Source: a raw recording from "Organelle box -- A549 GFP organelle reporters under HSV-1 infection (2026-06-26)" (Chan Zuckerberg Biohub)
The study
Live A549 human lung adenocarcinoma cells, each well carrying one GFP-tagged organelle marker, were left uninfected or given mCherry-tagged herpes simplex virus 1 at MOI 3. They were imaged by spinning-disk confocal every 3 h.

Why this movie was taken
It is one field of a systematic collection, not chosen for what it shows. For this marker there are 32 infected fields (wells B3, C3) and 9 uninfected fields (well A3). Top left: GFP-tagged SLC3A2, a plasma membrane marker. Top right: label-free phase reconstructed from brightfield, one plane. Bottom left: the virus's mCherry, which fills infected cells, one plane. Bottom right: Hoechst (DNA), one plane. There are seven frames, at 0, 3, 6, 9, 12, 15 and 18 h after virus was added; 0.352 µm per pixel. GFP is a maximum projection that may not span the cells' whole depth. Fluorescence is reduced in size, with gamma 0.7 and fixed contrast; the brightest parts can saturate. Bleaching, drift and focus are uncorrected. Cells can move, divide or detach unseen between frames. Fields of one well may overlap and are not independent replicates.

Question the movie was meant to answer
What, if anything, changes in the plasma membrane marker, cell shape, viral signal and nuclei over 18 h after virus is added, and when?

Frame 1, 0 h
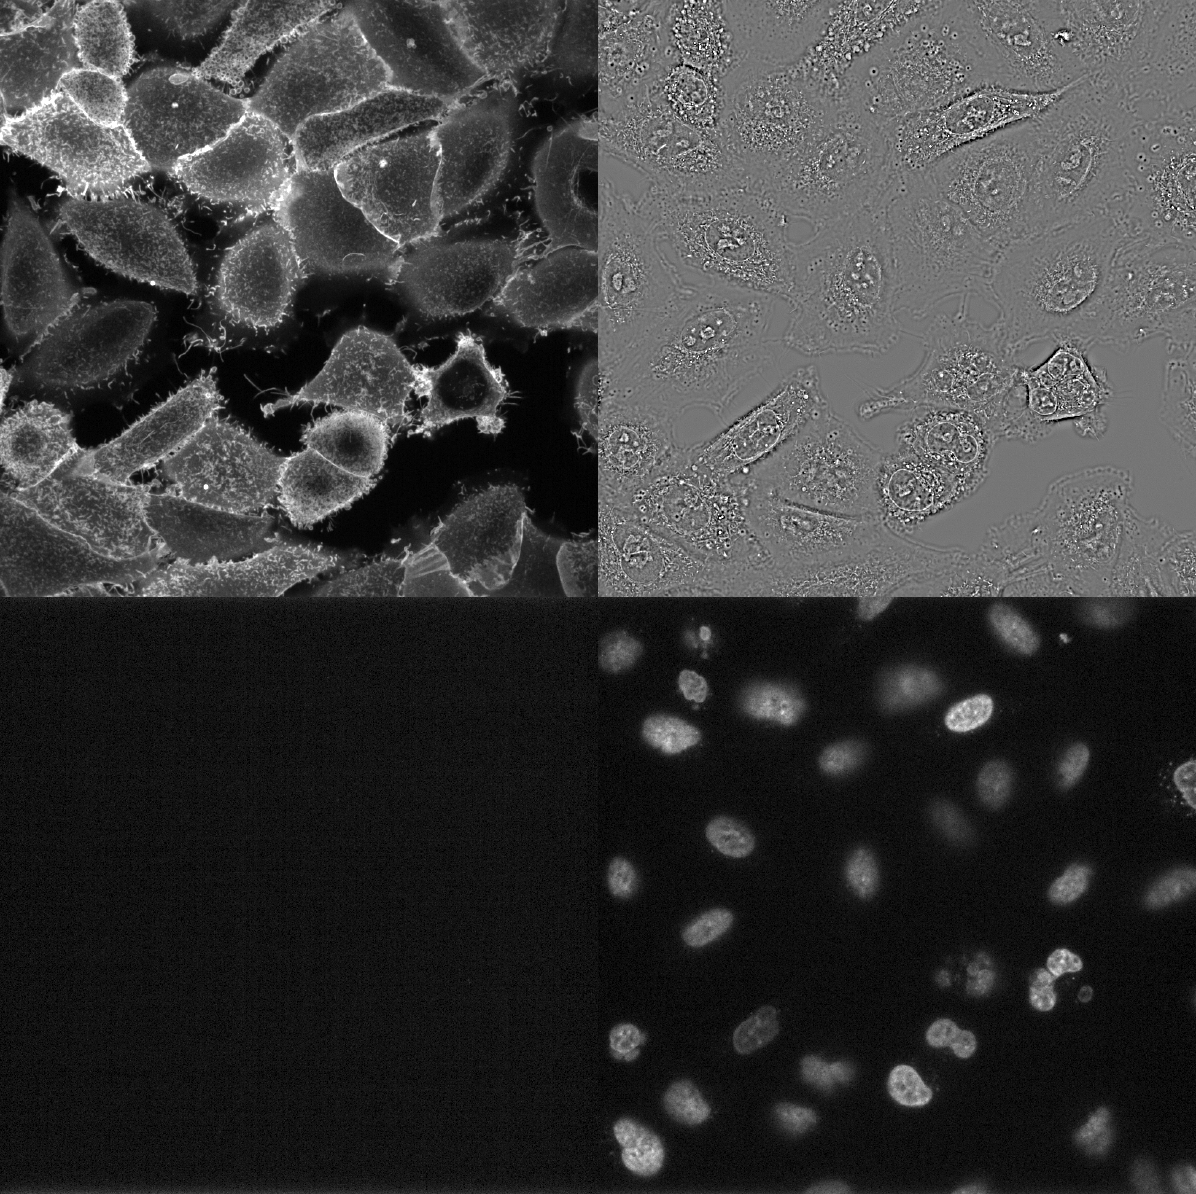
The plasma membrane of these A549 lung carcinoma cells is outlined by GFP-tagged SLC3A2 (CD98hc), a glycoprotein that is known from other work to escort amino acid transporters such as LAT1 to the surface and to bind β-integrins. The marker therefore reports both the cell's outline and a protein working in nutrient uptake and adhesion. HSV-1 has to fuse with this membrane or with an endosome, send its genome into the nucleus, and express its genes there. At MOI 3, about 95% of cells should receive at least one infectious particle if the titre holds in A549. The experiment asks how surface, shape and nucleus then change.

At 0 h the cells carry no detectable mCherry, as expected before viral gene expression. They are spread in loose, subconfluent islands, and SLC3A2 marks short, microvillus-like projections on their upper surfaces, brighter seams where neighbours meet, and fine filopodia or retraction fibres at free edges. Marker level varies between cells, probably through expression and height. Most nuclei are smooth ovals, with nucleoli visible in phase. Several are lobed or accompanied by small DNA bodies, and one contracted, angular cell bears clustered membrane protrusions. These irregularities are too early to blame on viral replication; chromosomal instability or ordinary stress is likelier.

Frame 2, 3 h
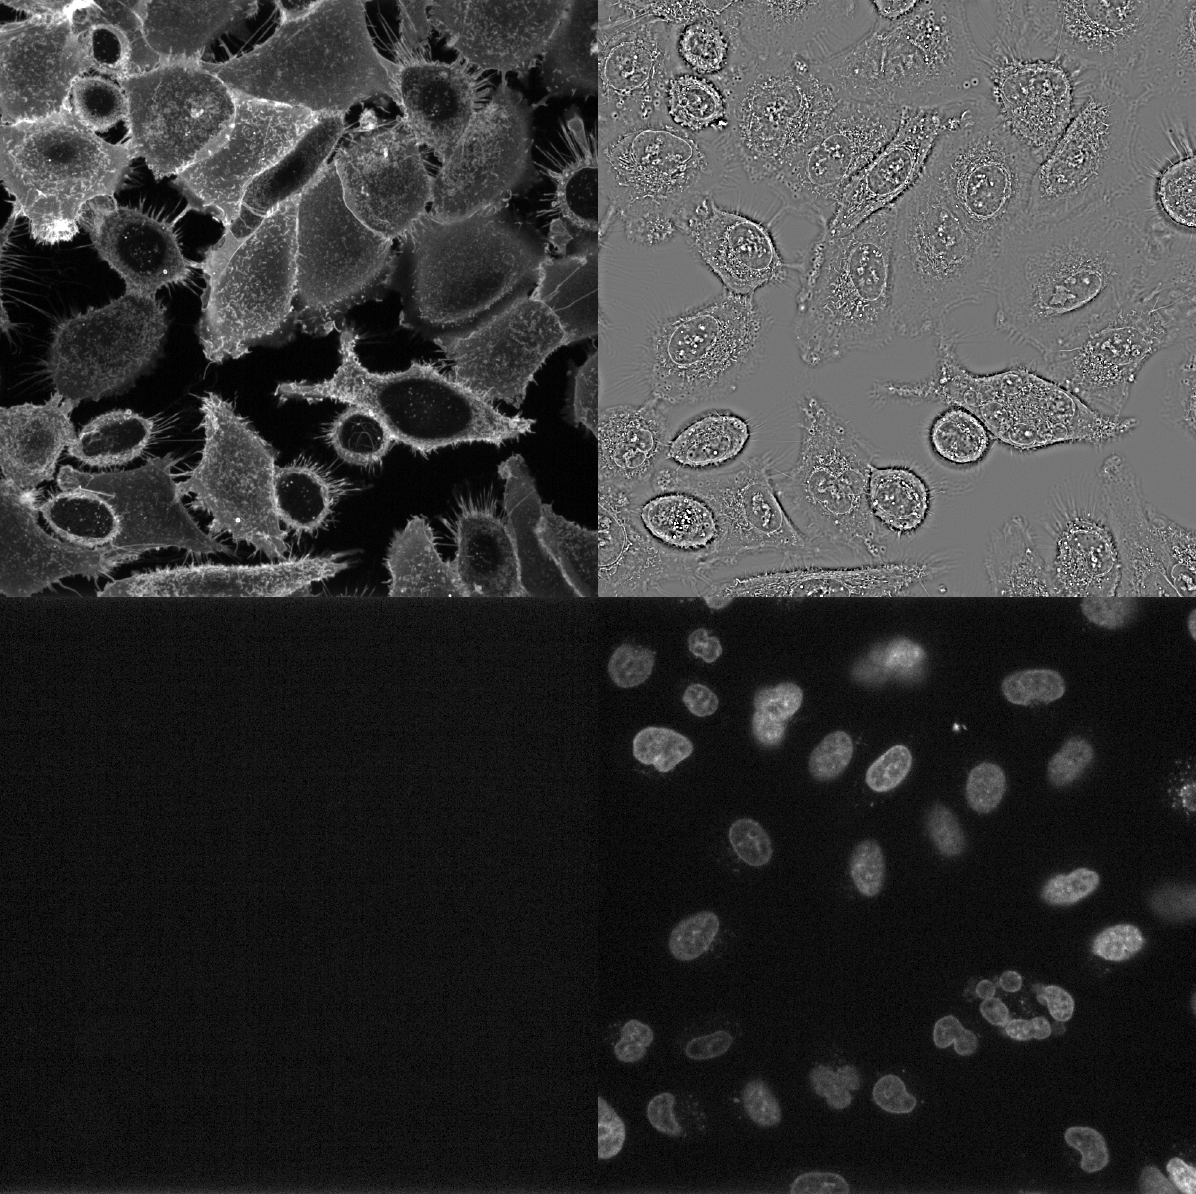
Some cells have pulled in their edges and become taller while most of their neighbours stay spread, so adhesion or cytoskeletal tension is changing cell by cell. The contracted cells have compact outlines, dense phase rims and long SLC3A2-lined fibres, probably retraction fibres still tethered to the substrate. Their dark centres more likely mean that the cell top lies above the projected depth than that membrane has lost the marker; uninfected cells rounded for mitosis show the same dark centre. A compact pair joined along a shared seam at 0 h has separated into two rounded cells.

No mCherry is detectable, so infection cannot be assigned to any cell. Yet uninfected fields stay flat over the same 3 h apart from dividing cells, whereas dense phase contrast here grows from about 8% to 19% of the field without mitotic figures. Exposure to the virus stock therefore fits better than imaging stress or ordinary motility; newly made viral proteins could act before the reporter has matured. Nuclei show no general condensation, although DNA in one or two contracted cells is slightly brighter at the nuclear rim, partly perhaps because lifting brings those nuclei into focus. The multilobed cluster now lies in a broad, spindle-shaped cell; re-spreading, overlap or fusion of two earlier neighbours cannot be distinguished across 3 h.

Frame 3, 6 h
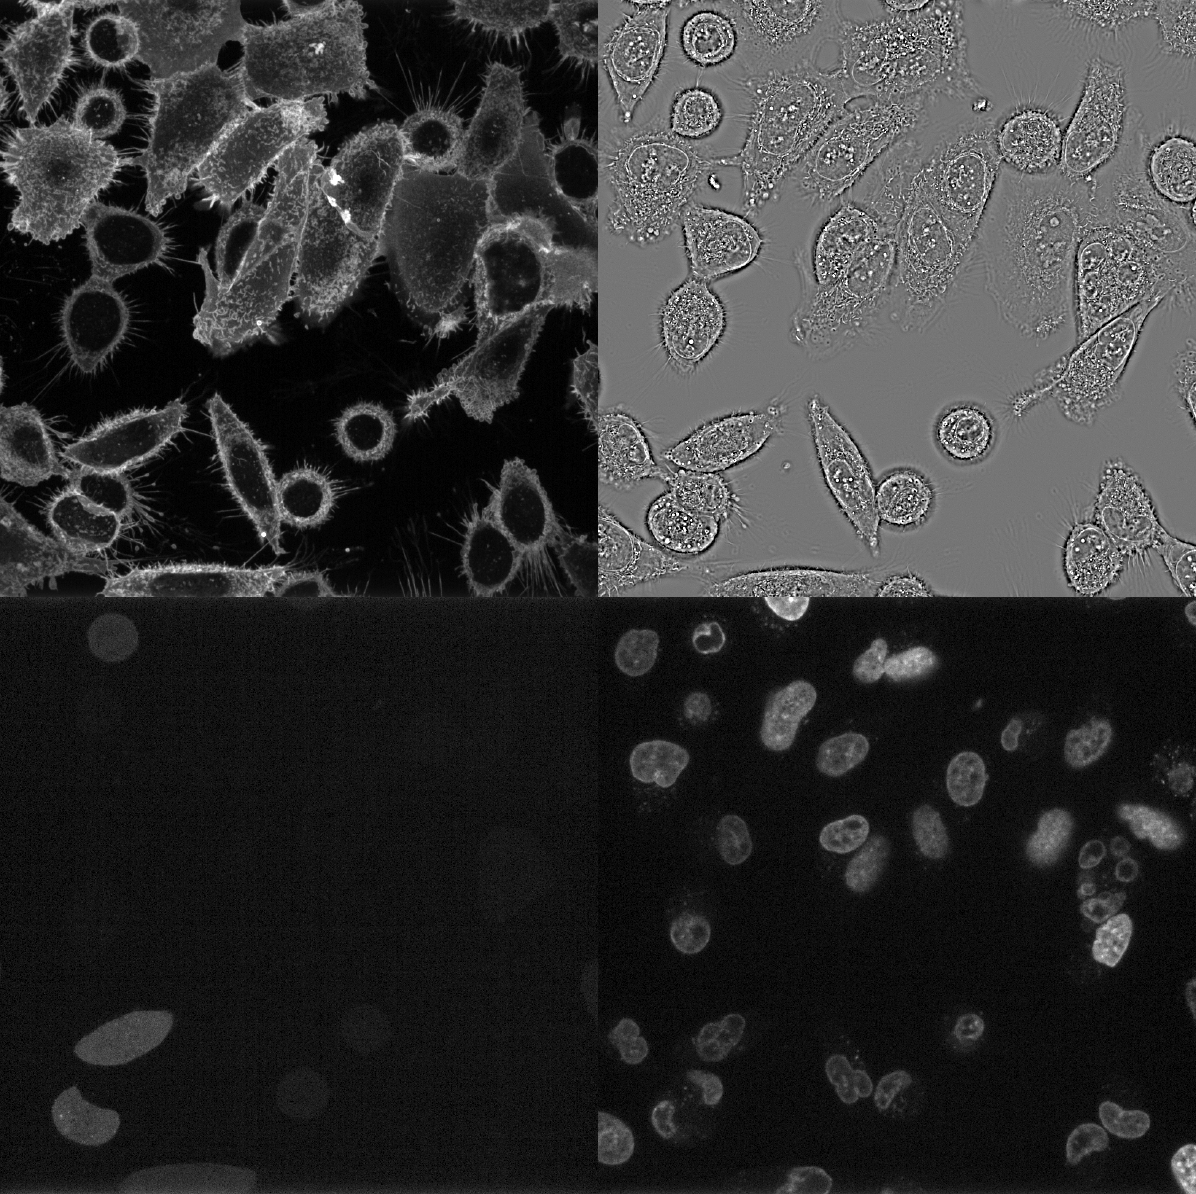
Viral gene expression has now become detectable: mCherry marks about seven of some 35 nuclei, strongest in two cells that were already contracted at 3 h. Weaker mCherry appears in several rounded cells and in the cell with multiple DNA bodies. The early contraction therefore now looks linked to infection; the rounded positive cells had compact outlines at 0 h but lacked dense phase rims, so they rose after virus was added.

Contraction has also spread well beyond the mCherry-positive cells. Many flat cells have narrowed or rounded, opened wide gaps and left SLC3A2-lined fibres on the substrate, so adhesion is probably weakening while cortical tension persists. Uninfected fields instead spread and fill their gaps over these hours, so the cells without mCherry are probably infected below detection or responding to infected neighbours or the inoculum. One strongly positive cell has elongated, so rounding is not the only outcome. SLC3A2 still outlines every contracted cell, arguing against wholesale surface loss, although the outline has dimmed in some. It also gathers in bright clumps along the seam between two flat neighbours, probably folded or ruffled membrane.

DNA forms a ring or crescent at the nuclear rim in at least two mCherry-positive rounded cells, and the small DNA bodies now look ring-like. Uninfected nuclei stay filled, so expanding viral replication compartments pushing chromatin outward become likely.

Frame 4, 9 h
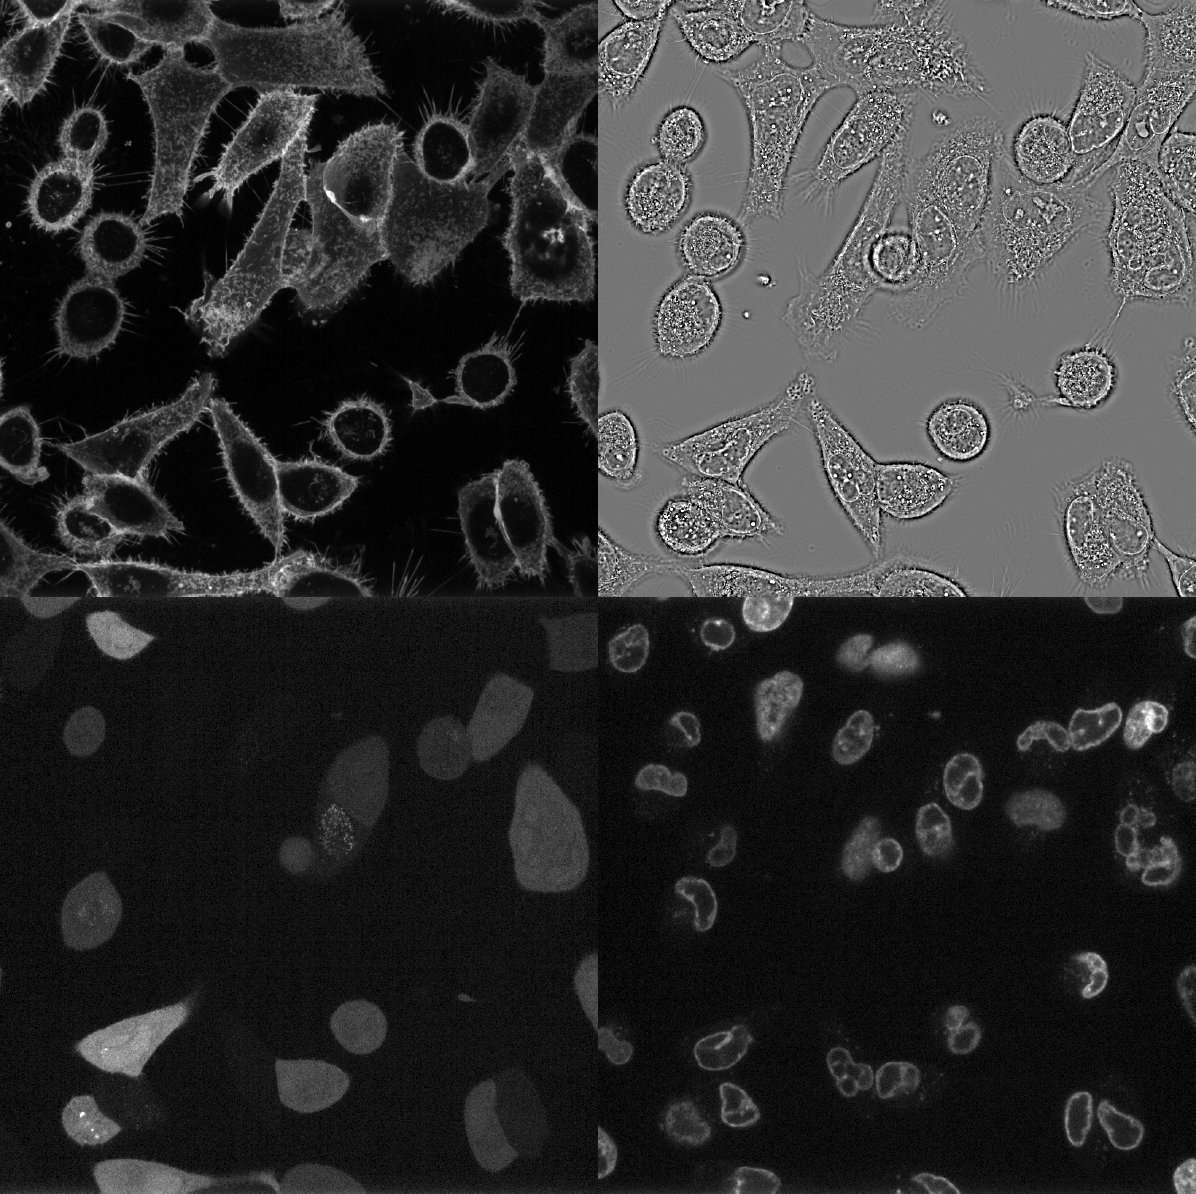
Viral gene expression has spread through much of the population: more than half the nuclei (about 22 of 38) now carry mCherry, in cells that include some still spread, and the earliest positive cells have brightened. Some contain mCherry puncta; in one dim flat cell fine puncta lie over the nucleus, so nuclear or nuclear-envelope deposits are as likely as cytoplasmic vesicles.

Many nuclei now have DNA in a bright rim with internal strands around dark spaces, a pattern absent from uninfected fields. This strengthens the 6 h idea that replication compartments push host chromatin outward, as shown with labelled compartments elsewhere (PMC6832731). A few mCherry-negative cells show similar nuclei, so the reporter probably lags behind or misses some infections.

Several mCherry-positive cells have re-extended: two rounded ones now taper, and a bright spindle cell has broadened. Meanwhile an elongated cell has apparently rounded, leaving an SLC3A2-lined tail tethered to the substrate. Adhesion and tension are therefore still being renegotiated.

SLC3A2 still lines the surface but more dimly: its signal per area of cells has fallen to about half its 0 h level, against 85–127% in uninfected fields, so bleaching explains little, though rounding hides some membrane. Several mCherry-positive cells now have marker patches inside their outlines. Endocytosis or altered Golgi-endosomal traffic could place it there, though folds of surface membrane in the projection are also possible.

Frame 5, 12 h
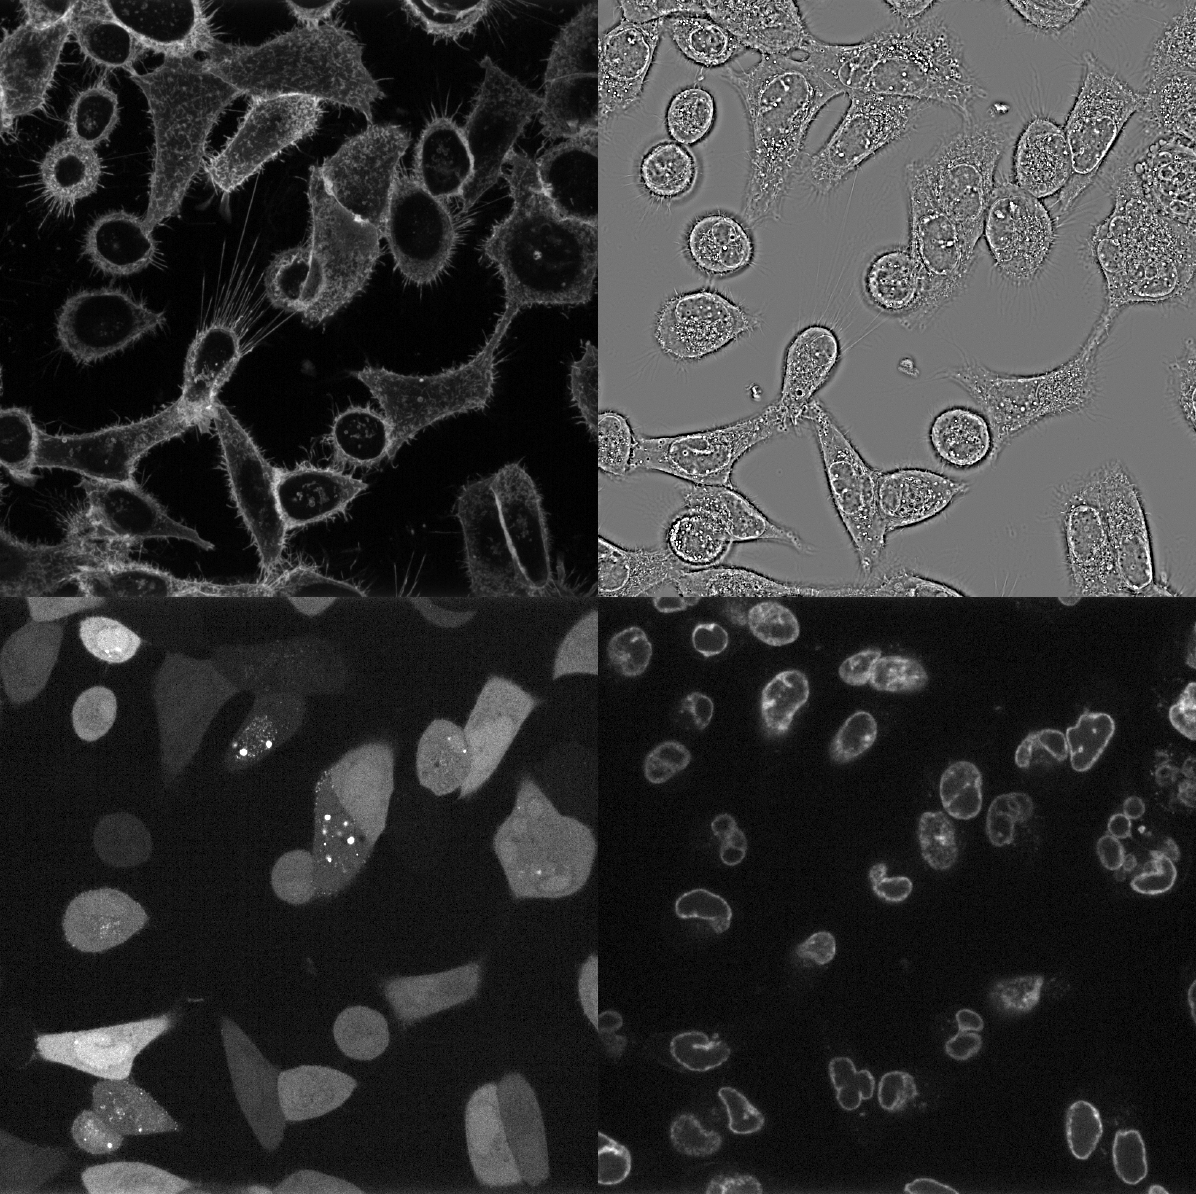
Viral gene expression now reaches about nine in ten cells, and most of those positive at 9 h have brightened. Delayed first-round infection or spread from neighbours could explain the late starters, some still flat. In one dim cell, fine mCherry puncta over the nucleus have given way to a few large bodies, mostly near its margin, and a neighbour now has both forms around its nucleus. Coalescing deposits in or against the nucleus fit; lysosomes, where mCherry resists acid, would have to cluster closely around it.

Cells still lose and regain adhesion. A long spindle without mCherry has contracted into a club, leaving SLC3A2-lined fibres stretched back over its former territory. A flat cell has become oval while its nucleus developed a DNA rim and dark spaces, still with little or no mCherry, supporting infection missed by the reporter. Conversely, the tailed round cell has apparently re-spread along its tail as mCherry appeared, so reporter onset and rounding are uncoupled.

SLC3A2 remains at the surface, while the rims of tracked rounded cells continue to dim slowly. Its internal patches have shrunk in the multinucleate-looking cell but are clearer in others, where they form clusters of small rings beside or over the nucleus. Vesicles or membrane infoldings fit that form. CD98hc can be recruited to the nuclear membrane in HSV-1-infected cells (PMC8146395), but no continuous marker rim follows the nuclei here. Uniform internalisation is not evident.

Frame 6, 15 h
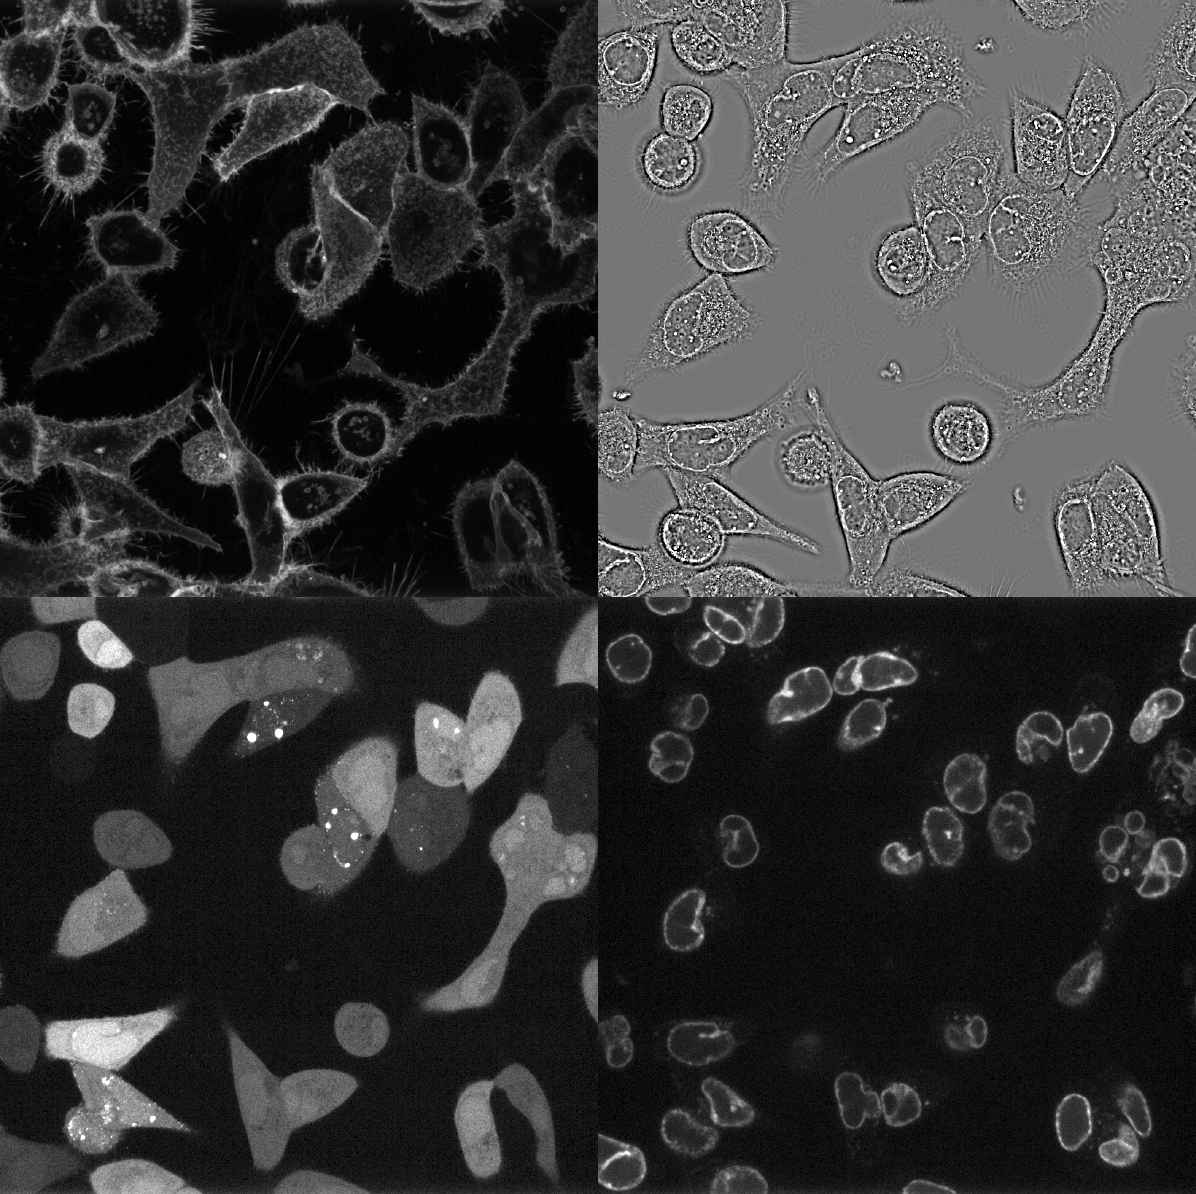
Some infected neighbours may now be fusing. The cell with multiple DNA bodies and the angular cell once linked to it by a narrow bridge share continuous, evenly bright mCherry through a broad neck, with no obvious SLC3A2 seam. Two flat cells in the upper island, separated by a sharp mCherry step at 12 h, have also become similar and nearly continuous. HSV-1 glycoproteins gB, gD and gH/gL can drive such fusion, but overlap and independent brightening remain possible. Matching brightness alone is weak evidence: a spindle and its tapered neighbour have also equalised since 12 h while a bright SLC3A2 seam still divides them. Other touching cells keep sharp mCherry boundaries, so any fusion is selective.

Re-spreading continues. The oval cell with rimmed DNA and little reporter has flattened, shows SLC3A2 across its visible surface again and has clearly turned on mCherry, supporting a delayed reporter. By contrast, the club has apparently collapsed into a granular ball with faint DNA and no clear mCherry, leaving its fibres behind; death or lifting out of focus could explain this. A cell with little mCherry now lies wedged between two bright neighbours, one of them bent into a crescent around it.

Rimmed nuclei persist widely. SLC3A2 remains at the surface of most cells, but dimmer than at 6–9 h on most rounded cells followed, while uninfected cells keep their signal; lower synthesis or increased removal is likelier than bleaching.

